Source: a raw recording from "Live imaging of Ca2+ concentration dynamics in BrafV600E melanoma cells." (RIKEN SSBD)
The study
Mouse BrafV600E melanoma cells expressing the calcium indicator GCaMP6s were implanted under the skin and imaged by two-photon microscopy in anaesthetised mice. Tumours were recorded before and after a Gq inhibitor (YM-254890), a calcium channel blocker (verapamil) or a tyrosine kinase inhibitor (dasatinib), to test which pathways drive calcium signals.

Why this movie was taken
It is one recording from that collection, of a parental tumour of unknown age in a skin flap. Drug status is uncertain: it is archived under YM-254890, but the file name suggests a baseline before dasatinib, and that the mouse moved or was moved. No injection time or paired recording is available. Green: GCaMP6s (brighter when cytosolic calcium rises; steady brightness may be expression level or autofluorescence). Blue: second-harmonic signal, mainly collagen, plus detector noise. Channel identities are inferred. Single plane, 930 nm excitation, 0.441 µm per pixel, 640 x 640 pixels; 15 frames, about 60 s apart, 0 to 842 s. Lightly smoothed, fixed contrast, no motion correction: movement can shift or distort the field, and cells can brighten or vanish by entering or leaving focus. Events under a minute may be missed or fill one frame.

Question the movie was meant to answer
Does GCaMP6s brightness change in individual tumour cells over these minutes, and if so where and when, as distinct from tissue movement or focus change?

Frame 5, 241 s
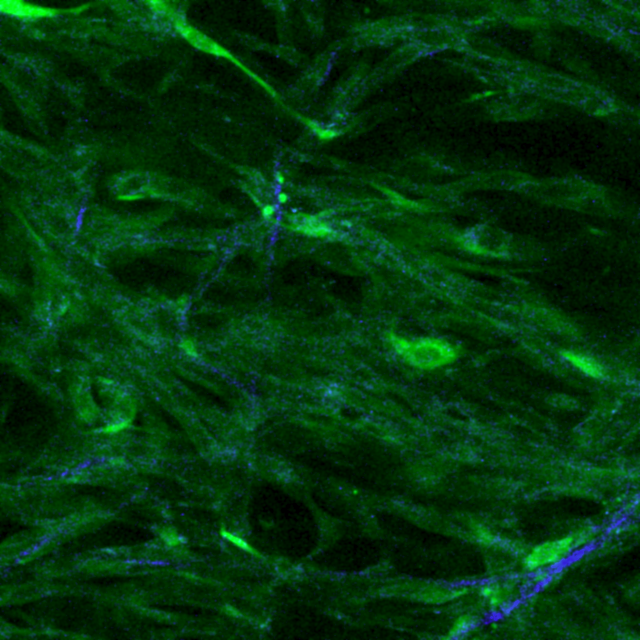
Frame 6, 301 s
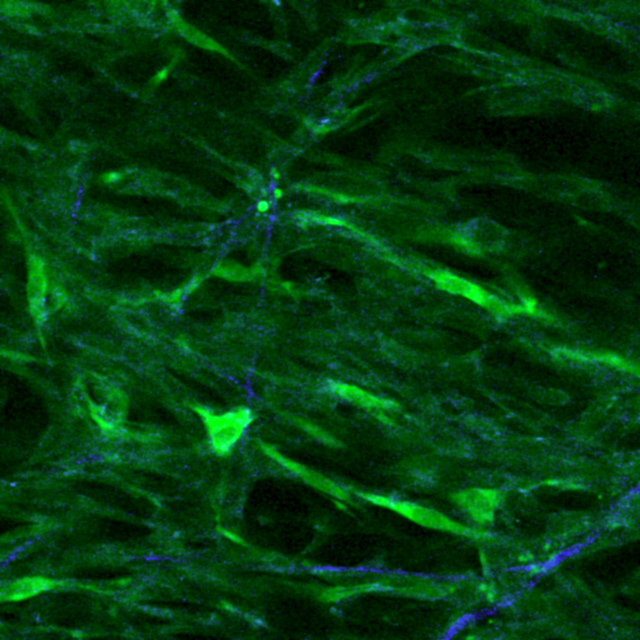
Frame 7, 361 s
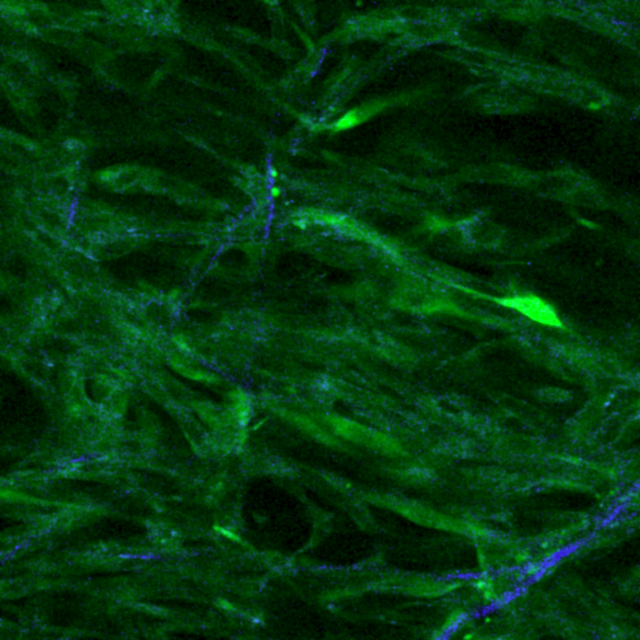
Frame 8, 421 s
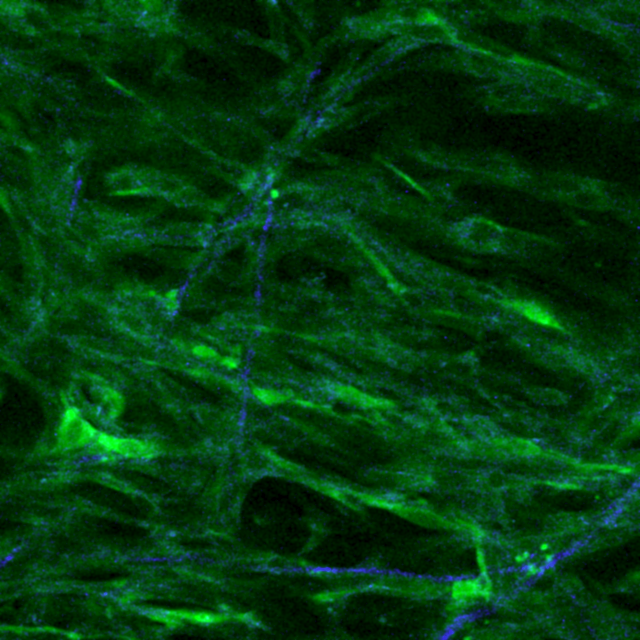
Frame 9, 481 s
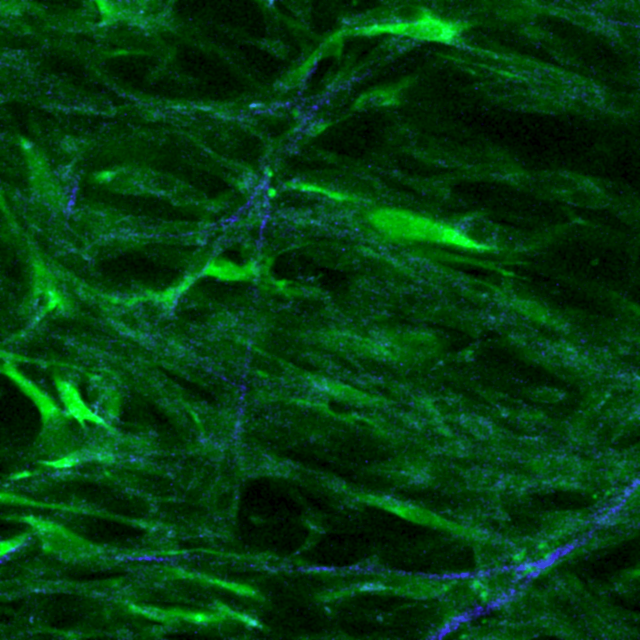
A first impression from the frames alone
The active set of cells, and the tissue depth, seem to replay after about six minutes. Pairs of frames six apart share bright cells. At 180/541 s these are the spindle cells right of the junction and below the centre. At 301/662 s they are the triangular cell, both stream cells, a left-edge cell and the long spindle cells right of the triangle. At 361/722 s the outer stream cell dominates. At 421/782 s cells beneath the ring, a compact cell at the lower-right strand and the spindle cell below the centre are lit. The collagen plane roughly repeats too (541 like 180, 662 like 301, 722 like 361, 782 near 421). The match is imperfect: 241/601 s agree only in part, the long bipolar cell recurs after 300 s, and the first frames do not fit. Either a slow process (vessel tone, anaesthesia, tissue contraction) moves the tissue and drives or exposes the same cells, or a repeated depth path revisits cells of fixed brightness. The notes treat depth families and cell repeats separately and do not report this shared lag. Fewer than two cycles are visible.

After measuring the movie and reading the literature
Six-minute repeat comes from a few cells
In one recording of a living mouse melanoma, a few central tumour cells lit up twice about six minutes apart, but 20 of the 32 cell-sized regions that lit up more than once showed no six-minute repeat, so the tumour as a whole did not replay its activity.

First, what speaks against the bold reading. No second movie exists, so a six-minute replay cannot be replicated. Of 52 cell-sized regions, 32 lit up more than once and only 12 had any six-frame repeat. The test for a co-activated group did not support one: regions shifted independently in time gave as strong a standardised overlap in 18-77% of trials across all 12 settings. Calcium-insensitive and physiological controls do not exist.

What is seen is narrower. After registration, frame-to-frame similarity of excess GCaMP signal peaks at a lag of six frames (0.26; corrected p = 0.013). Three of eight possible pairs carry most of it: 6/12 (0.66), 7/13 (0.44) and 8/14 (0.31), with 4/10 weaker (0.25) and four at 0.05-0.15.

Depth contributes but is not enough. Collagen also tends to recur at six frames (autocorrelation 0.74; corrected p = 0.16, or 0.03 from frame 4 on), and shuffling frames only within depth families raises the expected lag-six similarity to 0.13. The observed 0.26 still exceeds that (corrected p = 0.009). Frame 6 matches frame 8 in collagen as well as it matches frame 12, yet shares active cells only with frame 12. The triangular cell and the inner stream cell are bright in frames 6 and 12 and dim in others whose surrounding structure is similar. For these two cells a true brightness change is well supported; a Ca2+ rise is inferred.

The peak depends on very few cells. Masking two stream cells removes significance after correction; masking the triangle as well makes lag four larger. With regions weighted equally, the corrected p is 0.078, and only pair 6/12 shares clearly more regions than expected (6 against 2.5), some of them probably parts of one cell.

Timing is mixed. Gaps run from two to eight frames with a median of four, and 41 of 46 lie at three to seven against about 27 expected, a window chosen afterwards. Exactly six is enriched in 8 of 12 overlapping analysis settings, which favours some preference for six, but not at the main setting after depth stratification (7 against 5.2, p = 0.26).

The simplest account is that melanoma cells here brighten on their own schedules, minutes apart, and that a few bright central cells with gaps near six dominate the comparison. A locally coupled group remains possible: the stream cells repeat their order twice. The mechanism is untested.

The source paper was not found. The nearest opened work reports faster Ca2+ oscillations in glioblastoma; tissue shifts from breathing and vascular tone are known. Sampling once a minute may alias fast motion. Longer, faster volumetric recording with a reference marker would decide.

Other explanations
1. Local ensemble replay (about 15%). Triangle, inner and outer stream cells and a long spindle light together at 301 and 662 s; one frame later the outer stream cell dominates, both times. For: depth-matched pairs and the same order twice. Against: only one repeat; triangle still on in frame 13 but not in 7; standardised overlap unremarkable in 12 of 12 settings (p 0.18-0.77); the six shared regions at 6/12 include likely parts of one cell, and merging correlated regions within 250 px makes 6/12 no longer the best pair. That merge can also fuse truly co-active neighbours, so it is not decisive.
2. Repeated depth path exposing cells of fixed brightness (about 10% as main cause). For: SHG PC1 autocorrelation 0.74 at lag 6; shuffling within depth families raises the lag-6 null to 0.13, so depth explains part; exactly-six gaps lose significance in that shuffle. Against: 6/8 and 7/10 match in SHG but share almost no activity. Local tilt that SHG does not resolve is not excluded.
3. Slow systemic process driving both motion and cells (about 5%). For: depth and activity share lag 6. Against: most recurring regions do not follow it; no physiological log. Sampling every 60 s could alias breathing or other fast motion into a slow depth cycle (inference).
4. Repeated or spliced frames: excluded; registered pairs differ in many cells and no pair correlation approaches 1.

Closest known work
Nearest opened: PMC6213908 (passages), glioblastoma Ca2+ oscillations with periods of tens of seconds. Same: recurrent tumour-cell Ca2+ signals. Differs: melanoma in vivo, gaps of minutes, 60 s sampling. Left as new: only a possible local co-activation repeated once, unproven.
PMC11496778 (opened, passages): a single Ca2+ transient makes a cell discharge PGE2 affecting more than 1000 neighbours, in HeLa/MDCK culture. Same: single-cell transients could signal to neighbours. Differs: no melanoma, no recurrence in vivo.
PMC3543396 and PMC7187339 (opened, passages): intravital artefacts from respiration, heartbeat, vascular tone. Same: the motion rival. Differs: in the passages read, no six-minute cycle and no tumour calcium.
PMC7438061 and PMC6927941 (not opened; abstracts): spontaneous Ca2+ transients in oligodendrocytes; slow Ca2+ oscillations in striatal neurons. Differ in cell type and setting.
PMC10714580 (opened): commentary; no matching text.
From memory, untested: pacemaker-like cells in glioblastoma networks; the search quota ran out.

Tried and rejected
Flexible optical-flow registration swirled the lower field and edges; a stiff cubic warp replaced it (a check failed on a coding error), with the same lag-6 result (0.26). Pure depth replay was rejected as the sole cause; field-wide replay by equal weighting, masking and counts.
My earlier statement that six-frame gaps are not enriched held at one setting (p = 0.07-0.10) but not across the sweep (8 of 12 at p < 0.05, settings not independent), so it is withdrawn; depth stratification, run at one setting only, gave p = 0.26.
Could processing create it? The movie is a single plane with no projection or averaging over time; light smoothing cannot create a lag. Display scaling (inverse gamma applied) and clipping (at most 0.24% of pixels) understate bright peaks. One frame per 60 s can alias, and 14 usable frames limit every lag test. Residuals use the median of the same frames. Pair 6/12 and the masked cells were chosen after seeing the data. Some regions may split one cell. Frame 11 was poorly registered; removing it did not change the pixel result.
Cannot be run here: replication, a calcium-insensitive marker, volumetric depth, physiological logs.

